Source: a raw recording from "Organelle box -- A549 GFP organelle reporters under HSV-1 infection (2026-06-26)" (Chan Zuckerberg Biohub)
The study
Live A549 human lung adenocarcinoma cells, each well carrying one GFP-tagged organelle marker, are left uninfected or given mCherry-tagged herpes simplex virus 1 (HSV-1) at MOI 3 and imaged on a spinning-disk confocal.

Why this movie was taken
It is one of 32 infected fields (wells B5, C5) filmed with this marker, alongside 9 uninfected fields (well A5), for an archive of organelle reporters under infection. It was not chosen for what it shows. This field is from infected well B5. Top left: GFP-tagged G3BP1, a marker for stress granules, as a maximum projection that may not span the cells' whole depth. Top right: label-free phase, one plane. Bottom left: the virus's mCherry, which fills infected cells, one plane. Bottom right: Hoechst (DNA), one plane. Seven frames, at 0, 3, 6, 9, 12, 15 and 18 h after virus was added; 0.352 µm per pixel. Cells can move, divide or detach unseen between frames. Fluorescence is shown at gamma 0.7 with fixed contrast, and the brightest parts can saturate. Bleaching, drift and focus are not corrected.

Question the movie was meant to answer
No specific question is stated; in general, do the G3BP1 signal, viral mCherry, DNA stain and cell shape change over 18 h after HSV-1 is added, and if so when and in which cells?

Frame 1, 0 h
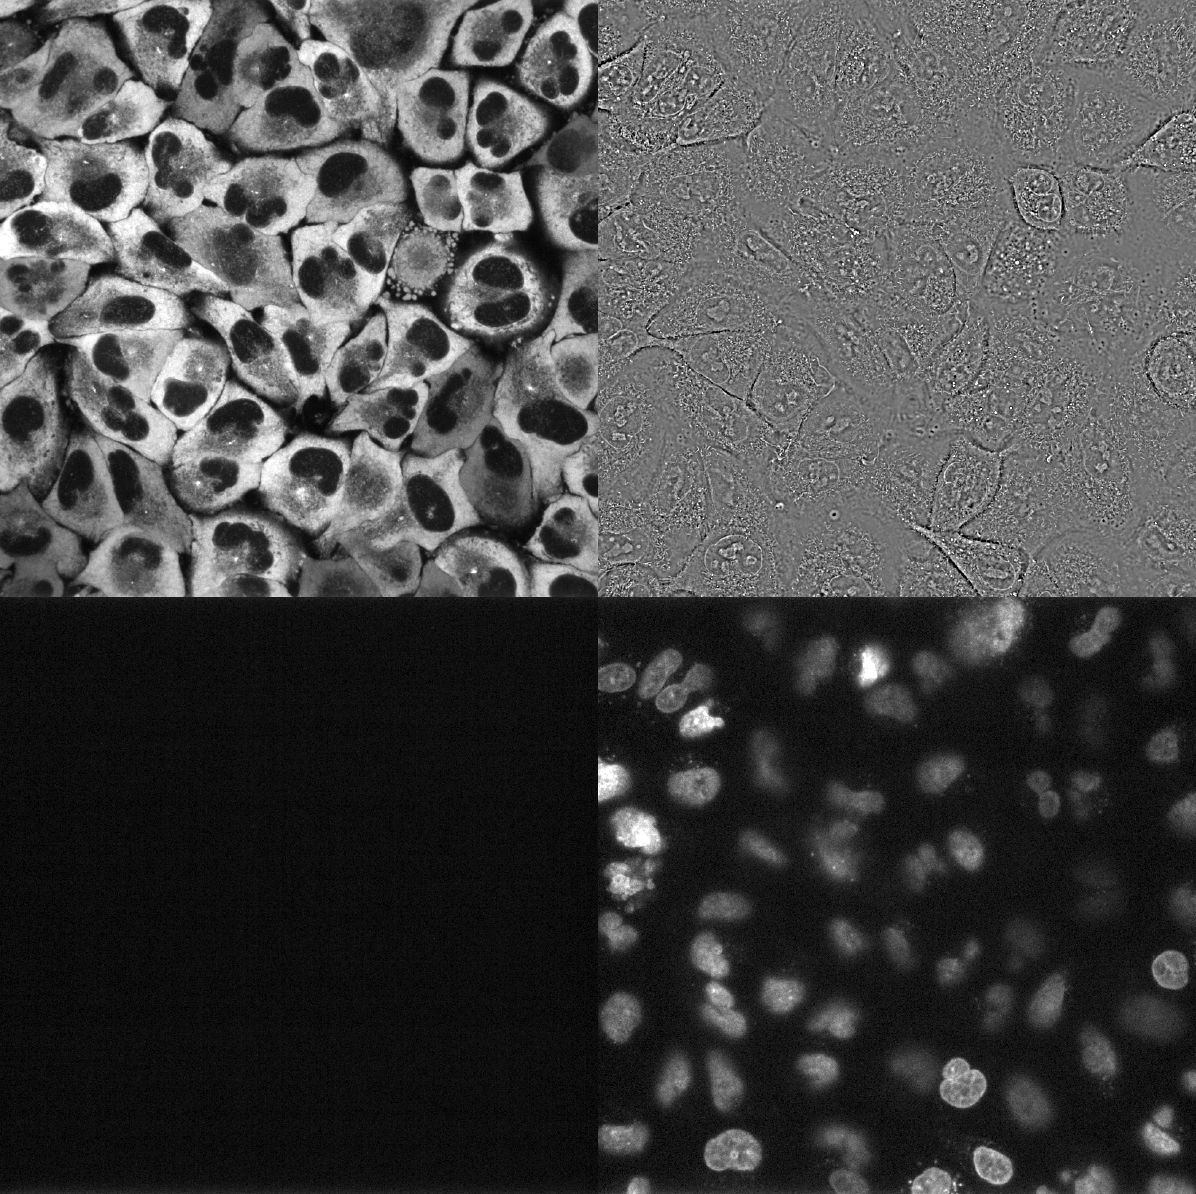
These A549 cells form a nearly confluent epithelial sheet in which GFP-G3BP1 reports the state of translation control. G3BP1 is an RNA-binding protein that normally stays dispersed in the cytosol. In other work, when stress kinases such as PKR phosphorylate eIF2α and ribosomes run off mRNA, the freed RNA drives G3BP1 to condense into stress granules. HSV-1 produces double-stranded RNA that can trigger PKR, but it also encodes countermeasures, including ICP34.5, Us11 and the RNase vhs. The experiment therefore probes whether infection provokes granules or the virus holds them off.

At 0 h the cells look largely unstressed by this measure: G3BP1 fills the cytoplasm smoothly and is excluded from the nuclei, at levels that differ between cells. A few cells carry one or several small bright puncta, often beside the nucleus; uninfected fields carry them at about the same density, so they belong to the line's baseline, as small granules or aggregates of the tagged protein. No mCherry is detectable, as expected before viral gene expression.

The population is not uniform beforehand. Many nuclei are lobed or multiple, suggesting earlier faulty divisions, and a few hold much brighter DNA, which one plane cannot assign to high DNA content or to condensation. One rounded cell is ringed by G3BP1-containing blebs, too early to blame on viral replication; blebbing alone shows a cortex loosened from the membrane, not whether the cell is dying.

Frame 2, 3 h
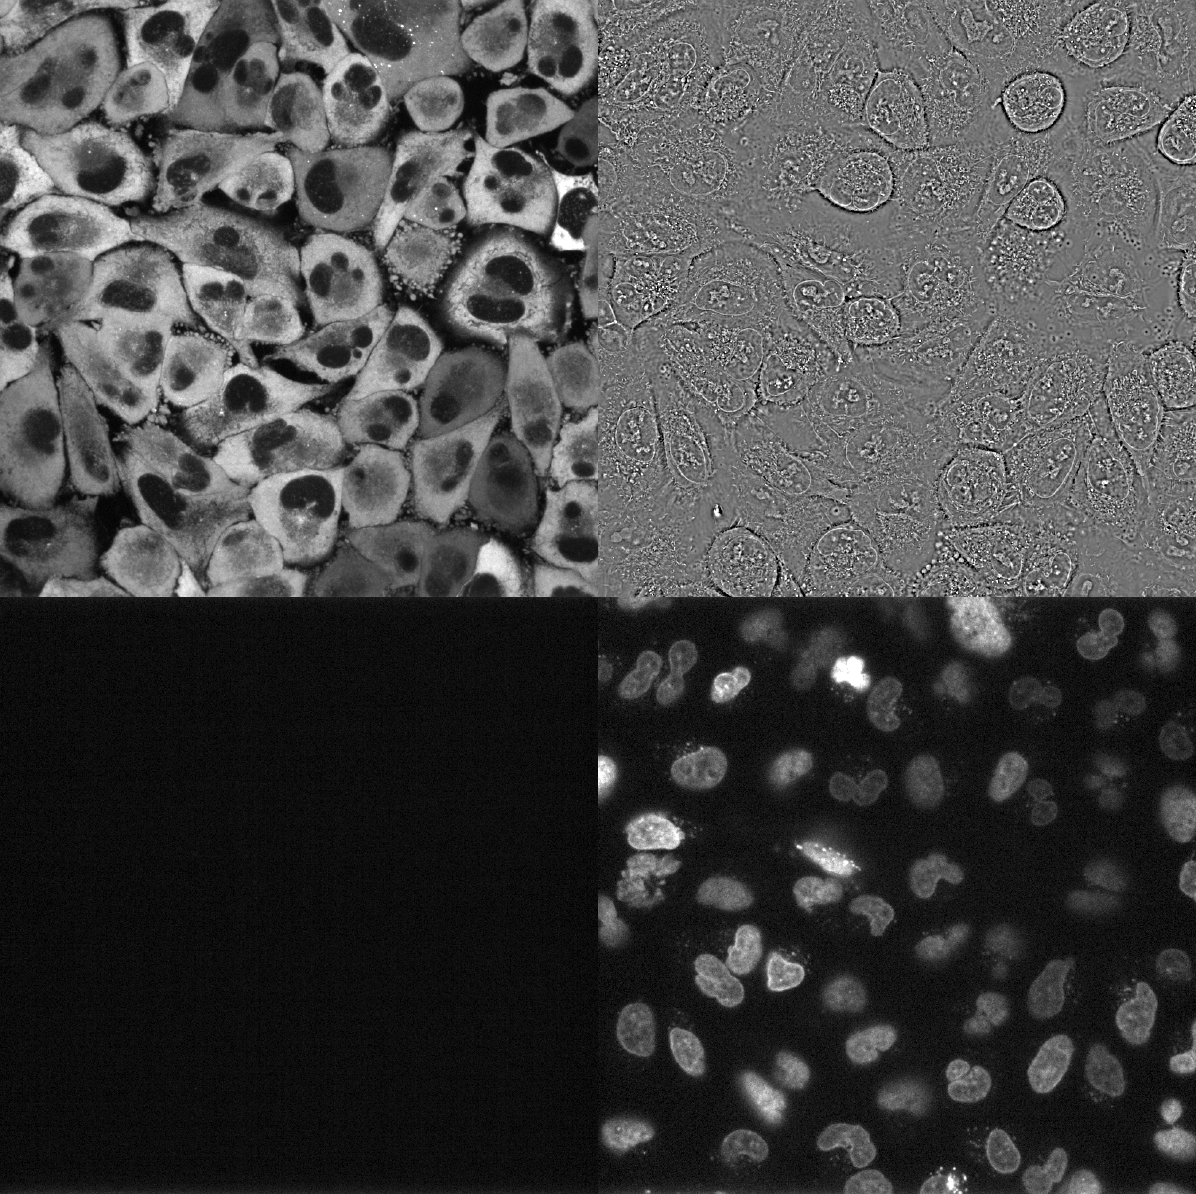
The cells begin to pull in their edges while translation stress, as G3BP1 reports it, stays low. Several have become rounder or narrower, with dark outlines in phase and narrow gaps at some borders, yet the sheet as a whole still covers as much of the substrate as before. Small G3BP1-containing beads now line many borders, probably blebs or remnants of retracting edges. Early viral remodelling of the cytoskeleton and adhesion could contribute. Uninfected fields imaged in the same way show no comparable rounding at this time, which makes handling or imaging stress less likely, although those cells are sparser and in another well.

G3BP1 remains mostly diffuse, with no widespread granules. One large cell at the field margin now shows scattered puncta around its nucleus, though a change in focus could have revealed them. mCherry is still undetectable, so infected cells cannot yet be identified; in other work, HSV-1 is only in its immediate-early to early gene phase by now, and mCherry also needs time to mature.

The blebbed cell is still in place.

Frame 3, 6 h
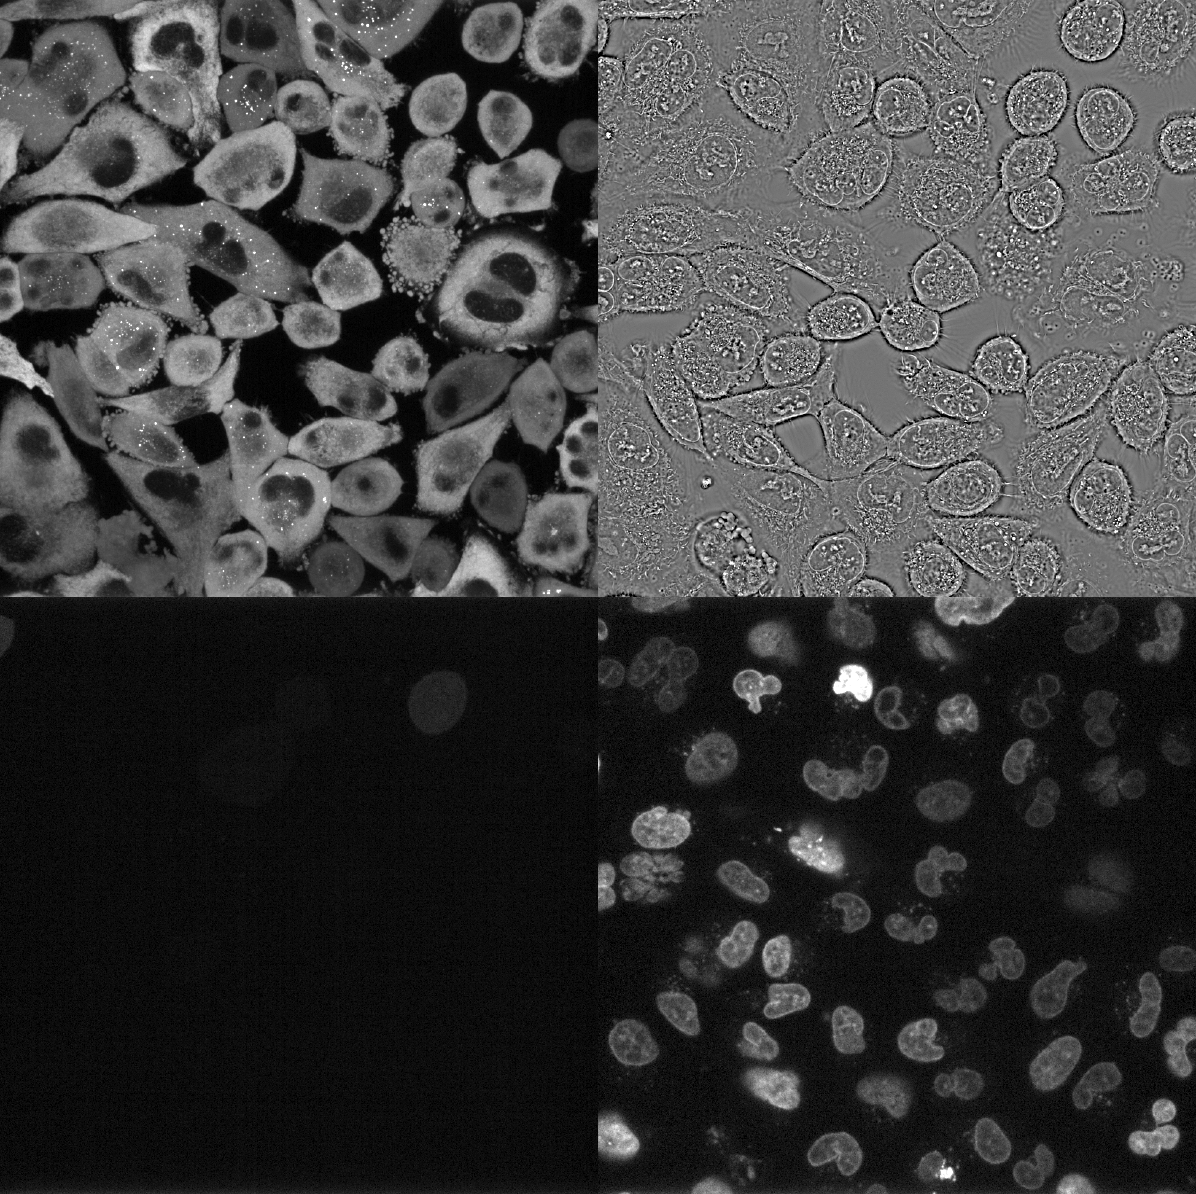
Translation stress now breaks out in many cells as the sheet comes apart. G3BP1, mostly diffuse at 3 h, has condensed into many small bright puncta in a sizeable minority, more than doubling the sharp puncta in the field; uninfected fields show no such rise. Flat, spread cells have them too, so thickening from rounding cannot account for them all. Double-stranded viral RNA activating PKR could explain stress granules, but the small, dispersed puncta could also be the G3BP1 bodies that RNase L produces in A549 cells given synthetic double-stranded RNA [PMC7008361].

The first mCherry appears: one rounded cell is clearly positive and a few others are barely so. The brightest keeps G3BP1 smooth, while most punctate cells lack detectable mCherry. With so few positives this is only a hint, but viral countermeasures may already be suppressing granules there. At MOI 3, many mCherry-negative cells are probably infected too, just earlier in expression or below detection.

The first nuclei are already being remodelled. In the brightest mCherry cell and at least one faint one, Hoechst has thinned centrally and drawn to the nuclear rim, as when viral replication compartments push host chromatin outward in other work [PMC6832731]. Most other nuclei look unchanged.

Many cells have shrunk or rounded, opening wide gaps, though the large binucleate cell stays spread and granule-poor.

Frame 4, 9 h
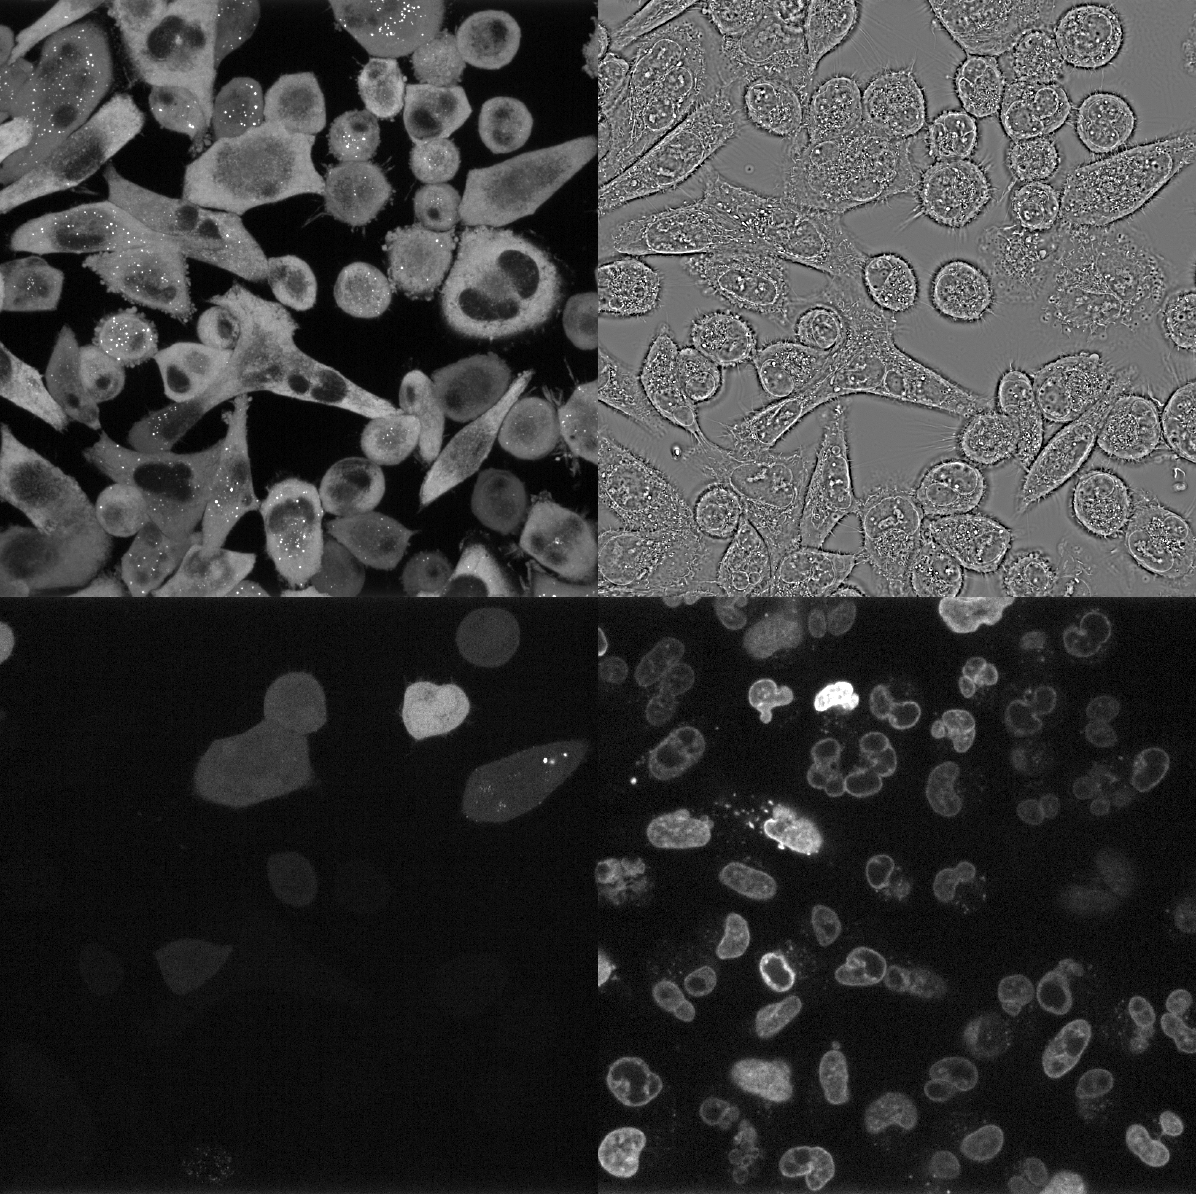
Infection now separates the cells into two states: those expressing viral mCherry strongly keep G3BP1 dispersed, while granules persist in cells with little or none. About eight cells are clearly positive, from one at 6 h, and all have smooth G3BP1, including a large spread one. This strengthens the 6 h hint that the virus, perhaps through Us11, ICP34.5 or vhs, which limits double-stranded RNA in other work [PMC6821131], blocks condensation. Unequal infection timing, or granule-forming cells restricting viral expression, would give the same pattern.

The nuclear remodelling seen in the first expressers at 6 h now reaches about a third of nuclei, so viral DNA replication has probably begun in many cells. Hoechst has thinned centrally and gathered at the rim in most mCherry-positive cells, but also in cells with faint or no mCherry, so mCherry probably undercounts infection.

Cell shape diverges: many cells round up, some with retraction fibres, while others stay spread or become spindle-shaped. The blebbed cell survives with fewer blebs.

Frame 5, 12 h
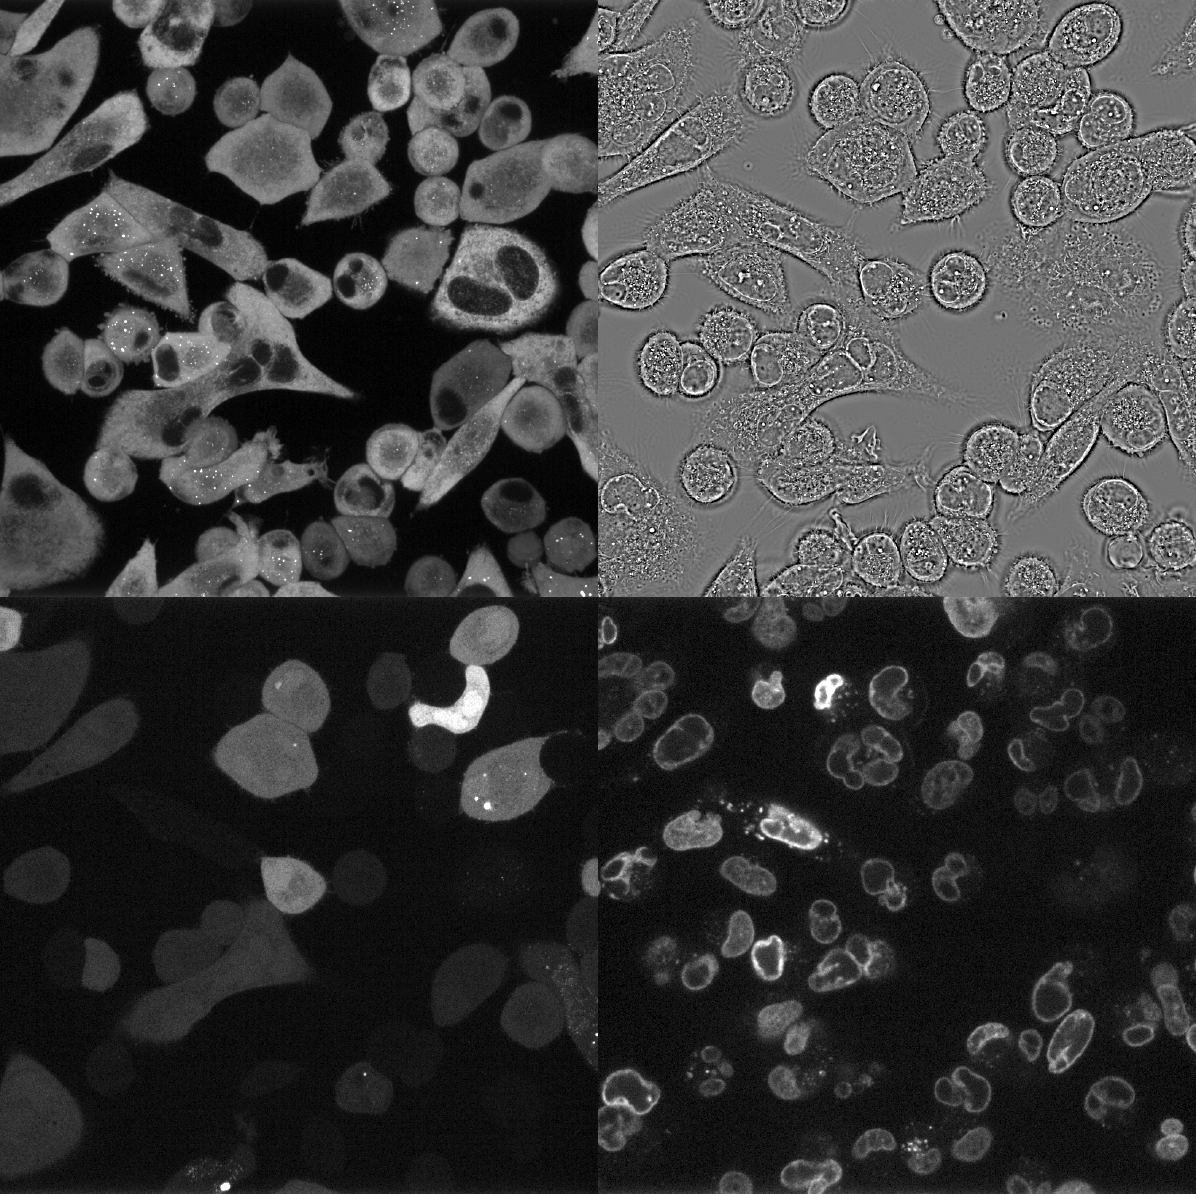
Viral gene expression spreads through the sheet, and granules dissolve in some infected cells but not all. About half the nuclei now lie in clearly mCherry-positive cells, and about four-fifths if faint ones count, while the field holds roughly half as many sharp G3BP1 puncta as at 9 h. The strongest expressers keep G3BP1 smooth. A large spread cell with clustered nuclei at the field edge is informative: it carried many puncta at 9 h, and what appears to be the same cell is now mCherry-positive and smooth. That favours later viral products dispersing granules, or their natural resolution, over granule-forming cells permanently restricting the virus.

The split seen at 9 h does not hold in every cell: a weakly positive cell beside the long multinucleate one already had mCherry and smooth G3BP1 then, and has puncta now, and a faintly positive rounded cell also has them. The newly punctate cell and the newly smooth one have similar mCherry, so the level of viral expression alone does not set the outcome; timing or the cell's own response probably matters too. Several mCherry-negative cells remain punctate.

More nuclei show clear rim-gathered DNA, consistent with expanding replication compartments. Some rounded cells have flattened again, so rounding is not simply a step toward death.

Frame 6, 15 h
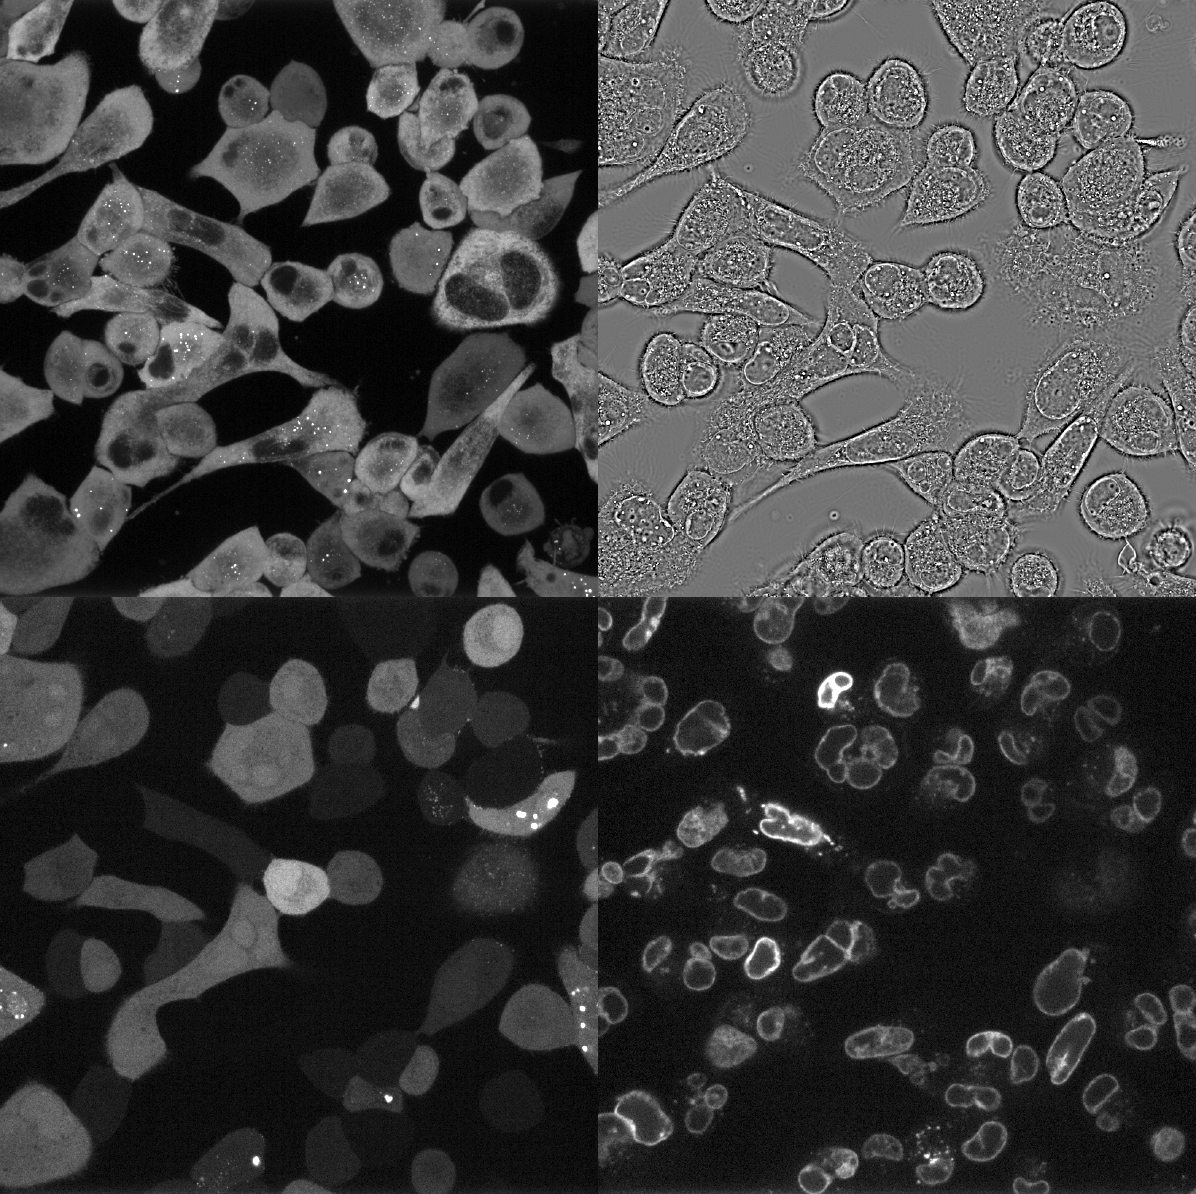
Infection keeps spreading, but rising viral expression does not reliably dissolve G3BP1 condensates. mCherry is now detectable in about four-fifths of nuclei or more, including the large binucleate cell, and many strong expressers stay smooth. Yet the rounded cell touching the brightest remaining expresser, already punctate at 12 h, keeps its clear puncta while its mCherry rises about fourfold, and the weakly positive cell beside the long multinucleate one still carries prominent condensates without gaining mCherry. This weakens my 12 h argument for dispersal by late viral products; timing, viral dose or the cell's own response may decide the outcome. Two neighbouring mCherry-negative cells have rounded while keeping their puncta, and a long, spread punctate cell also lacks mCherry.

Rim-gathered DNA is now widespread, fitting continued viral DNA replication. Obvious death remains limited. The brightest expresser of 12 h, then squeezed between rounded neighbours, is no longer seen, leaving at most a small bright remnant; it may have lysed or detached, or been overlain and moved out of the single mCherry plane. One mCherry-negative cell at the field edge has blebbed and lost G3BP1 signal, and is probably dying.

